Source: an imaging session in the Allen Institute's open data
# When an idle mouse stays still, its visual cortex begins to skip pictures

This mouse was supposed to lick whenever a flashing picture changed. It answered none of 342 changes and sat still for four fifths of the hour. The session therefore shows a primary visual cortex (V1) that is stimulated steadily while its owner leaves the task undone.

The cortex did not fade evenly. Most flashes still drew a full response. But once the mouse had been motionless for 20 seconds, about one flash in twelve drew almost none, and neurons at every depth fell quiet together. The signal from the eye was still arriving in those moments, and a change of picture nearly always broke through.

## The circuit and the experiment

V1 receives the retina's signals through the thalamus. That input is densest in layer 4 and the bottom of layer 3, and local connections amplify it and spread it to other layers. Layer 1, at the surface, holds scattered inhibitory neurons among axons from distant parts of the brain.

The mouse, a four-month-old female, was held by the head and was free to move on a wheel. It expressed the fast calcium indicator jGCaMP8s in excitatory and inhibitory neurons alike, concentrated in their cell bodies. A two-photon microscope followed 2,614 neurons about 9.5 times a second, in eight stacked planes 400 µm wide and 45 to 330 µm deep. Only eight pairs in neighbouring planes were close and correlated enough to be suspected of being one cell. Activity is given as ΔF/F, the percentage rise in a cell's fluorescence over its baseline.

Natural pictures appeared for 250 ms, separated by 500 ms of blank grey. One of eight pictures repeated until another replaced it, and 169 flashes were omitted. Five blank minutes came before and after, and a film ended the session. In the standard training sequence, this stage uses a second set of pictures that the mouse has already met. Licking after a change would have earned water, and five extra changes at the start came with a free drop. Only 36 licks were registered, 24 of them in the first minute and a half. The record does not say why the mouse did not perform.

The visual code itself was healthy. Some 77% of neurons responded reliably to at least one picture, rising from 32% at 86 µm to about 90% below 250 µm. Half of the responders answered only one or two pictures. Activity in the first 160 ms identified the new picture at virtually every change, in trials held out for testing.

## Long stillness brings shared failures

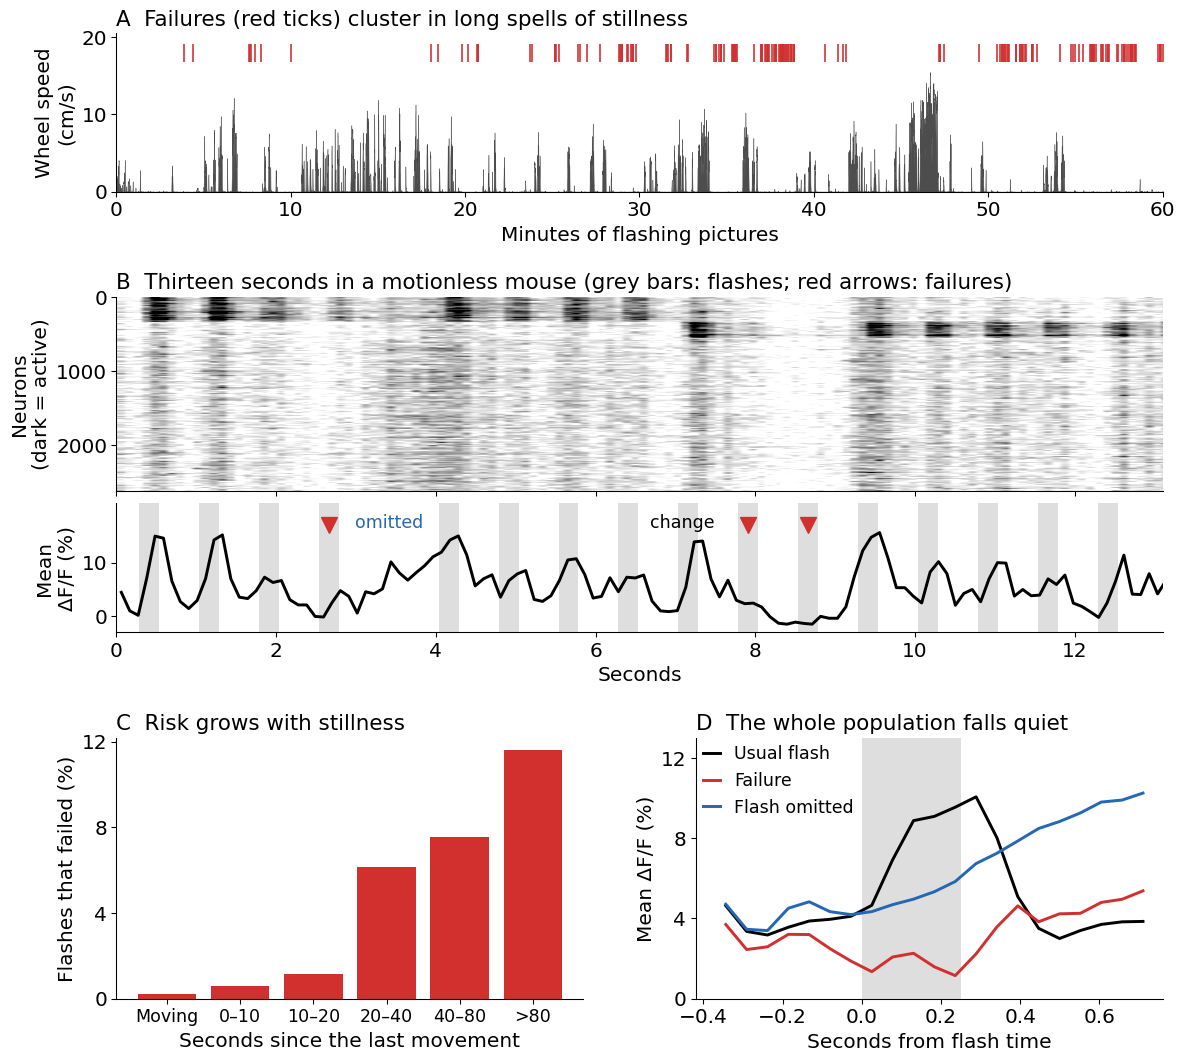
Responses varied continuously in size from flash to flash. Call a flash a failure when the neurons that normally answer that picture reach less than a quarter of their usual response. Of 4,630 flashes, 179 failed. The rate was 0.2% while the mouse moved, about 1% after 10 to 20 seconds of stillness, 6% after 20 to 40 seconds and 12% beyond 80 seconds (panel C). Failures became commoner as the hour wore on, but elapsed time does not explain the link. In the first half hour, 4.0% of flashes failed after more than 20 seconds of stillness, against 0.1% otherwise. In the second, the figures were 11.8% and 1.1%.

A failure involved the whole imaged volume. When the upper five planes failed, the lower three typically gave no response either. Mean activity during the flash was 2% ΔF/F instead of 9%, and 97% of neurons were quieter than usual. No cell body reliably brightened. Failures were also brief. They never spanned more than three flashes, and the next flash typically recovered 91% of the normal response.

Activity was often falling before the picture appeared (panel D). About a quarter of the omissions in long stillness were just as quiet, so the failed flash need not have caused the silence. Yet most flashes that met a quiet cortex still roused it. In long stillness, 15% of those arriving in the quietest quarter of moments failed, against 7% of the rest. Deep silences lasting 0.7 to 1.4 seconds occurred 21 times during the task, always after more than 20 seconds without movement. A large population burst filled the gap after 16% of failures, against 3% of ordinary flashes in the same state, though such bursts were at least as common after omissions.

These shared silences resemble the "off" periods of a drowsy cortex. Other work shows that head-fixed mice often fall asleep, the more so the longer they have been still (Turner and colleagues, 2020). Inhibition from the thalamic reticular nucleus can also impose local slow waves on the cortex (Lewis and colleagues, 2015). Drowsiness is the likeliest explanation here, but no pupil or electrical measurements were available to confirm it. The silences may also depend on the flashing. They largely vanished in the 50 still seconds after the last flash, but that is a single stretch, and one came just after it.

## A thin band of neurons marks beginnings and endings

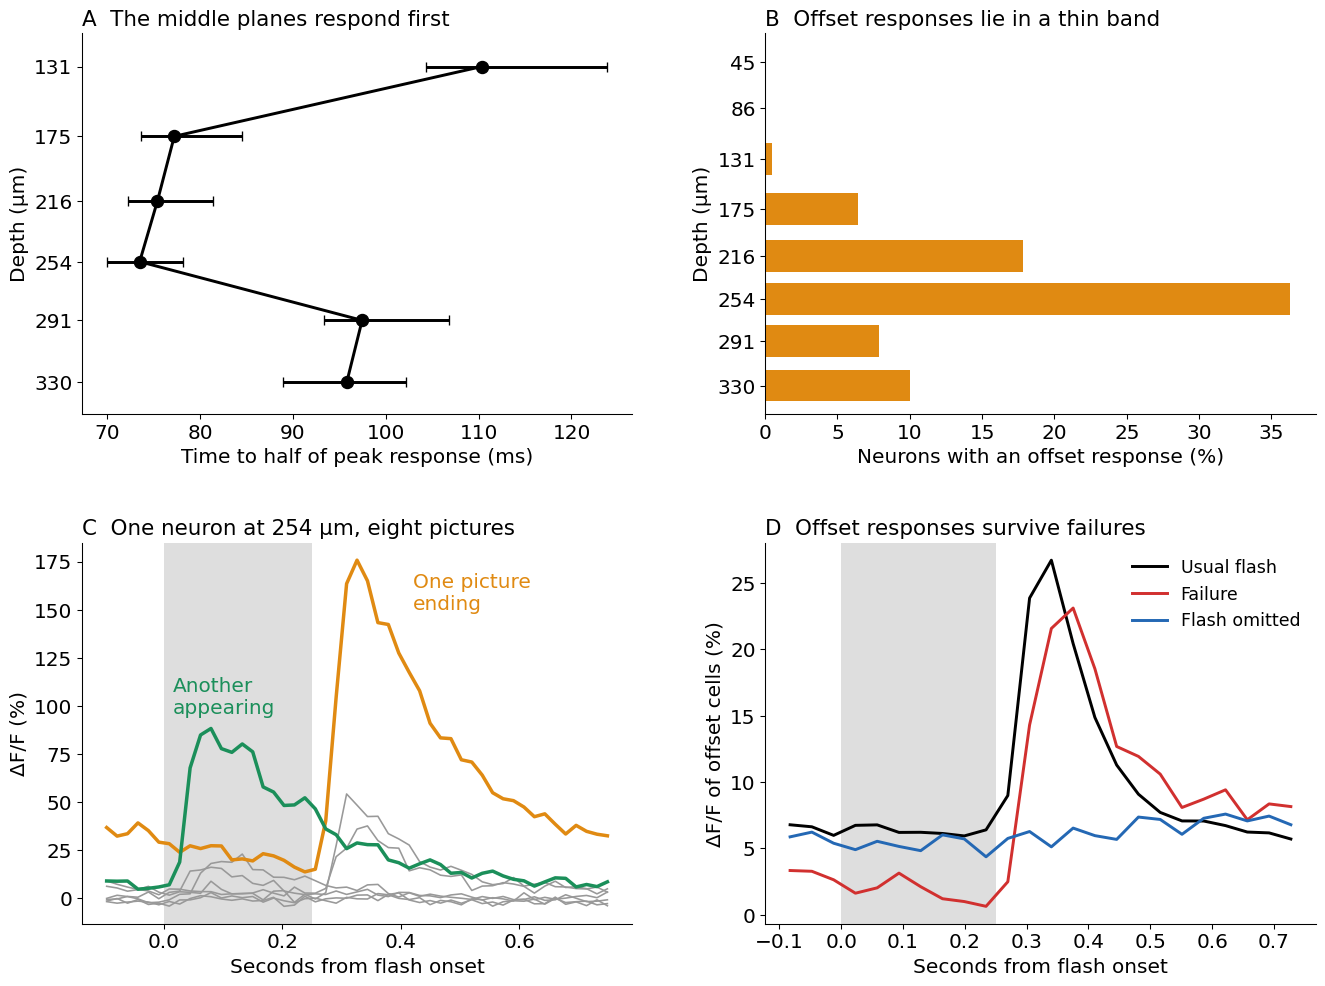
Responses did not begin everywhere at once. Strongly driven neurons between 175 and 254 µm reached half their peak about 75 ms after a picture appeared. Those at 131 µm needed 110 ms, and those at 291 and 330 µm about 97 ms (panel A). The planes at 131 and 254 µm were scanned simultaneously, so their difference, about 20 ms at the start of the rise and 37 ms at half peak, is not a clock error. The deeper of the two led for all eight pictures, and also among cells with responses of similar size. The lag of the two deepest planes is less secure, because their calcium signals were slower in general.

The lower part of the fast band also reported when a picture disappeared. In all, 328 neurons gave a fresh burst about 50 ms after at least one picture ended. They made up 36% of the cells at 254 µm and 18% at 216 µm, but only 8 to 10% in the two deepest planes, 6% at 175 µm and 0.5% at 131 µm. The two most superficial planes had none (panel B). These offset responses recurred in separate trials and were absent from the neuropil, the mesh of fibres around each cell. They did not occur when a flash was omitted.

Offset responses were selective: 199 of the 328 cells marked the end of just one picture. Most also answered the onset of some picture, but only 26% preferred the same one for both events. Panel C shows a cell that fired when one picture arrived and when a different one left.

This is what a neuron fed fairly directly by the thalamus should do. If it prefers light in one spot, then both the arrival of a bright patch and the removal of a dark patch will excite it. The band is therefore probably the thalamic input zone. Its nominal depth is shallow for layer 4, and no anatomical marker settles whether it is layer 4 or deep layer 3.

## During a failure, the picture still reaches the cortex

A blink or a missing video frame would also abolish a response. The offset cells argue strongly against both. On failed flashes they rose by 18% ΔF/F when their picture ended, against 17% on ordinary flashes, though a little later (panel D above). The response was still specific to the right picture.

A remnant of the onset response survived too. Strongly driven cells kept 35% of their first burst, but only 19% of their later, sustained response. That early remnant identified the picture on 94% of failures, where chance is 12.5%. It was not calcium left over from earlier flashes, since the same measure fell to chance on omissions.

A failure thus spares the signal at the end of the stimulus, keeps a third of the one at its start and loses most of the activity between them. One plausible mechanism is that a brief thalamic volley arrives but cannot start the mutual excitation that sustains cortical firing. Another is that a drowsy thalamus passes only brief bursts. Imaging the cortex alone cannot separate the two.

## A changed picture breaks through

Although the mouse never licked for them, changes evoked 1.7 times the population response of repeated flashes. The advantage was gone by the second flash. Sham changes, in which the same picture carried on, gave a ratio of 1.0. The boost was 1.8 to 2.0 between 131 and 216 µm and fell to 1.3 at 330 µm. It did not need an active animal: it was about 1.6 during movement and 2.0 in long stillness.

Changes were also protected from failure. In long stillness only 2 of 156 failed, where repeats of the same pictures predicted about 13. The flash before a change failed 8% of the time and the flash after it 11%. A change therefore got through without lastingly rousing the cortex. The example in the first figure shows a full response to a new picture, followed at once by two failures.

The simplest account is adaptation. Repetition weakens the pathways that carry one picture, until their drive is sometimes too small to lift a quiet network. A new picture uses rested pathways. In keeping with this, failure rates in long stillness ranged from 1% to 20% between pictures, and the most effective picture failed least. Across all eight, however, the relation between strength and failure was not statistically reliable.

A minority of neurons ran the other way. While 569 responded clearly more to the first flash of their preferred picture, 73 responded clearly less and grew with repetition. Depressing and sensitizing neurons are known to coexist in V1, under the control of different inhibitory cells (Heintz and colleagues, 2022).

## A quarter of the neurons climb when the screen stays blank

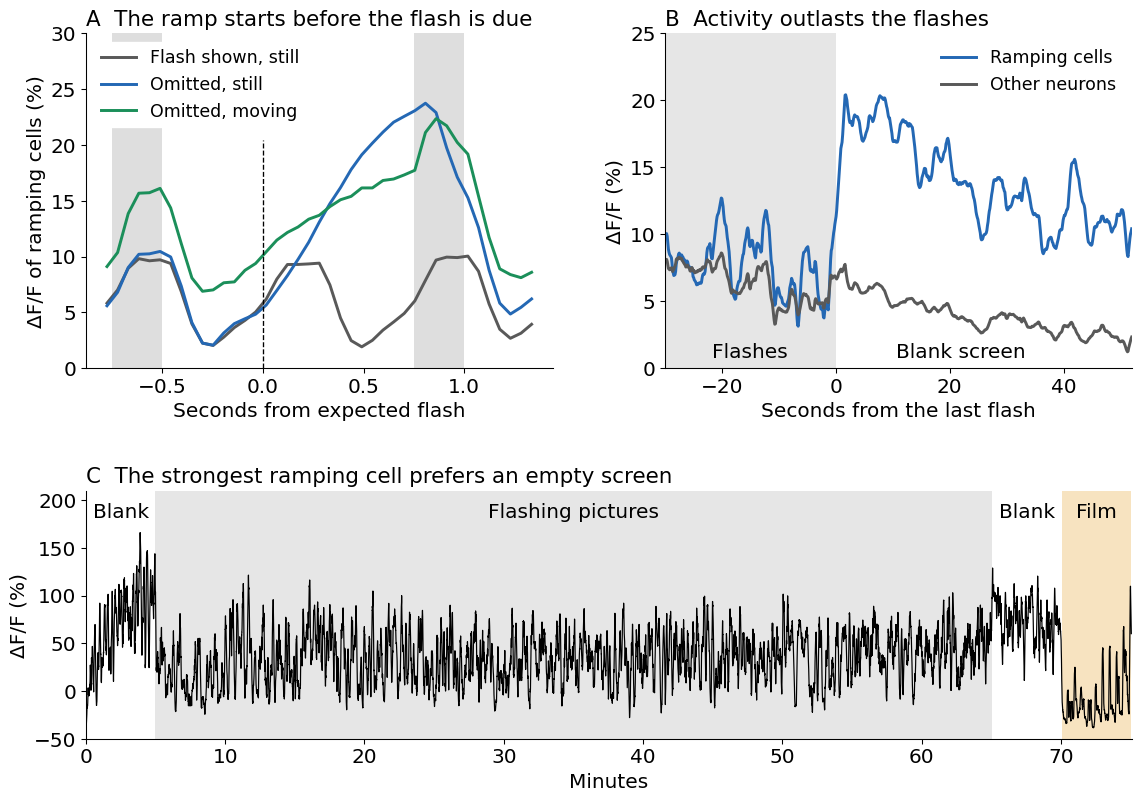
Omitting a flash did not leave the cortex idle. Late in the lengthened gap, mean activity was 8.7% ΔF/F, as high as during a picture (8.6%) and well above an ordinary gap (3.6%). The rise was clear in 688 neurons, 26% of the total. Their share grew from 9% at 131 µm to 43% at 330 µm, and they included 15 of the 39 layer 1 cells. Each cell's ramp was consistent between alternate omissions (correlation 0.93), and their raw signal rose over four times as much as the surrounding neuropil.

Such ramps are best known in VIP interneurons, a small class that inhibits other inhibitory cells (Garrett and colleagues, 2020). A quarter of all neurons is far more than that class could supply, and more than the usual share of all inhibitory cells together. Many of the ramping cells here are therefore probably excitatory. Of the whole group, 84% also responded to pictures.

The ramp looks more like recovery than surprise. It began about a quarter of a second before the flash was due (panel A), and 93% of these cells were already climbing in ordinary gaps. When the flashes ended for good, the cells stayed high long after any particular flash could have been expected. They averaged 18% ΔF/F over the first dozen seconds and 11% after 30 to 50 seconds (panel B). Before the task, on the same blank screen, they had averaged 7%. Electrode recordings in this task likewise found cortical firing that ramps straight through the omitted flash (Nitzan and Buzsáki, 2025). One detail leaves room for a timing signal: the slope here roughly doubled around the moment the flash was due.

The ramp was twice as large in stillness as in movement, a rise of 17% ΔF/F against 8%, although only 23 omissions fell during movement. About half of that difference arose because the cells started higher in the moving mouse. A reasonable guess is that each flash leaves a wave of suppression from which these cells rebound, and that movement makes the trough shallower. Unlike the failures, the ramp did not grow as stillness wore on. It was 18% ΔF/F in the first 20 seconds of rest and 16% thereafter, so it does not seem to track the state that brings failures.

## Two cells that prefer nothing at all

Two neurons at 131 µm, about 50 µm apart, took this behaviour to an extreme. All eight pictures suppressed them, and omissions raised them by 116% and 83% ΔF/F, the largest and third largest ramps in the population. They were most active during the blank periods (panel C above). When the film began, their raw fluorescence fell by 45% and 32%, while the neuropil around them did not dim. No other neurons were suppressed as much by the film.

They behave like cells that are switched off by visual contrast, and they might be VIP interneurons, though their type is unknown. They also offer a further check on the failures. Had the cortex simply missed a picture, these two should have surged as they did for omissions. Instead they fell quiet with the rest.

## Movement changes which neurons are active

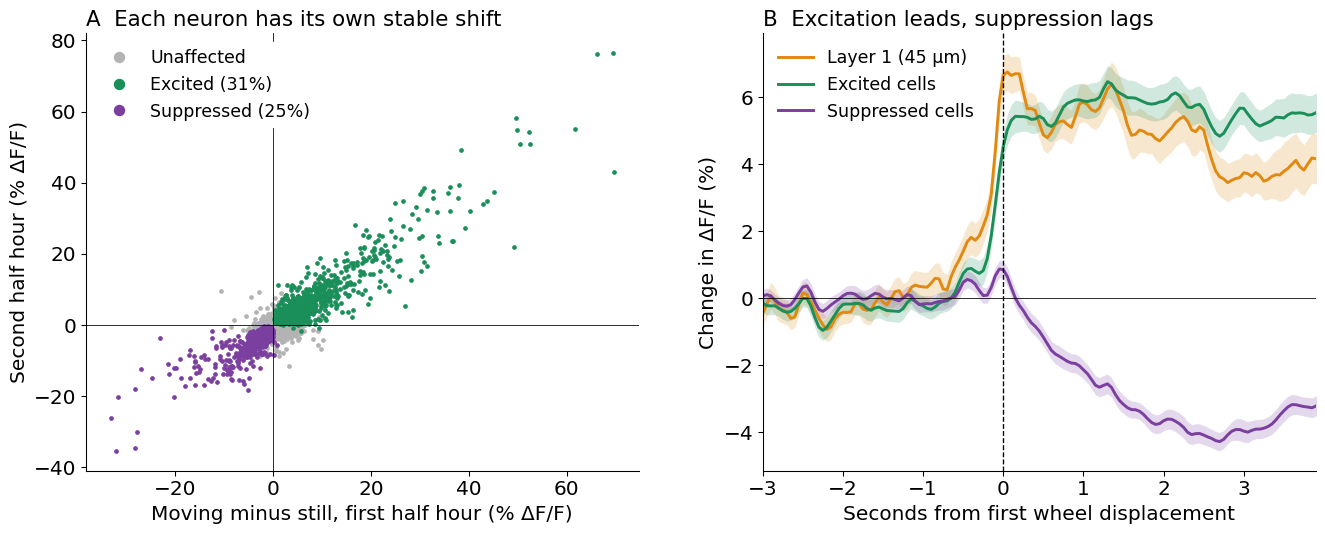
The mouse moved in short, slow bouts, typically at 4 cm/s. Running is known to strengthen visual responses in V1, and these bouts did so modestly and unevenly. Among neurons strongly driven on average across the two states, the median cell gave 1.2 times its resting response, with the middle half of cells ranging from 0.8 to 1.8.

Overall activity levels shifted in both directions. With the picture taken into account, movement excited 31% of neurons and suppressed 25%, where chance would flag fewer than 1%. The typical shifts were +5% and −3% ΔF/F, but the two most excited cells gained about 75%. Excited cells were commonest at 330 µm (49%) and rarest at 131 µm (17%), where suppressed cells outnumbered them two to one.

Each neuron's shift was stable between the two half hours (correlation 0.91; panel A). It largely persisted on the blank screen (0.69), so it did not require pictures. Neuropil changes were much smaller. Rapid calcium fluctuations grew in 87% of excited cells, as expected from more firing. They shrank less consistently in suppressed cells, so tissue motion could account for some of the apparent suppression. A likely cause of the real shifts is that arousal and motor inputs excite particular neurons, including inhibitory ones that then hold others down.

## The cortex stirs before the wheel turns

Licks were too few to study, but the mouse began moving 88 times after at least six seconds of rest. Between about 0.55 and 0.1 seconds before the first clear turn of the wheel, layer 1 neurons had already risen by 2.0% ΔF/F, about 30% of their eventual peak. Their neuropil did not rise with them. That early rise was about twice as large as in any other plane. The deeper planes, however, had likewise covered a quarter to a third of their own smaller rises, so layer 1 stood out in strength more than in timing.

The wider group of excited cells reached half its rise about a tenth of a second before the wheel moved, only some 50 ms behind layer 1. Suppressed cells took another second to reach half their fall (panel B), a lag that slow calcium decay may exaggerate. An arousal or motor signal may reach all these depths at nearly the same time and drive the inhibitory cells of layer 1 hardest. The cells could also be following whisker or postural movements that the wheel cannot detect.

## What this session suggests

All of this comes from one patch of cortex in one mouse, on a day when it did not perform, so it says nothing about how V1 supports correct choices. It does show that the missing licks were not due to missing visual information in V1. It also separates two parts of the cortical response. Brief, picture-specific signals, clearest in a thin middle band, survived even the quietest moments, weakened at a picture's onset but intact at its end. The sustained activity between them depended on the animal's state, and it was lost mainly when the mouse had long been still and the picture was a repeat.

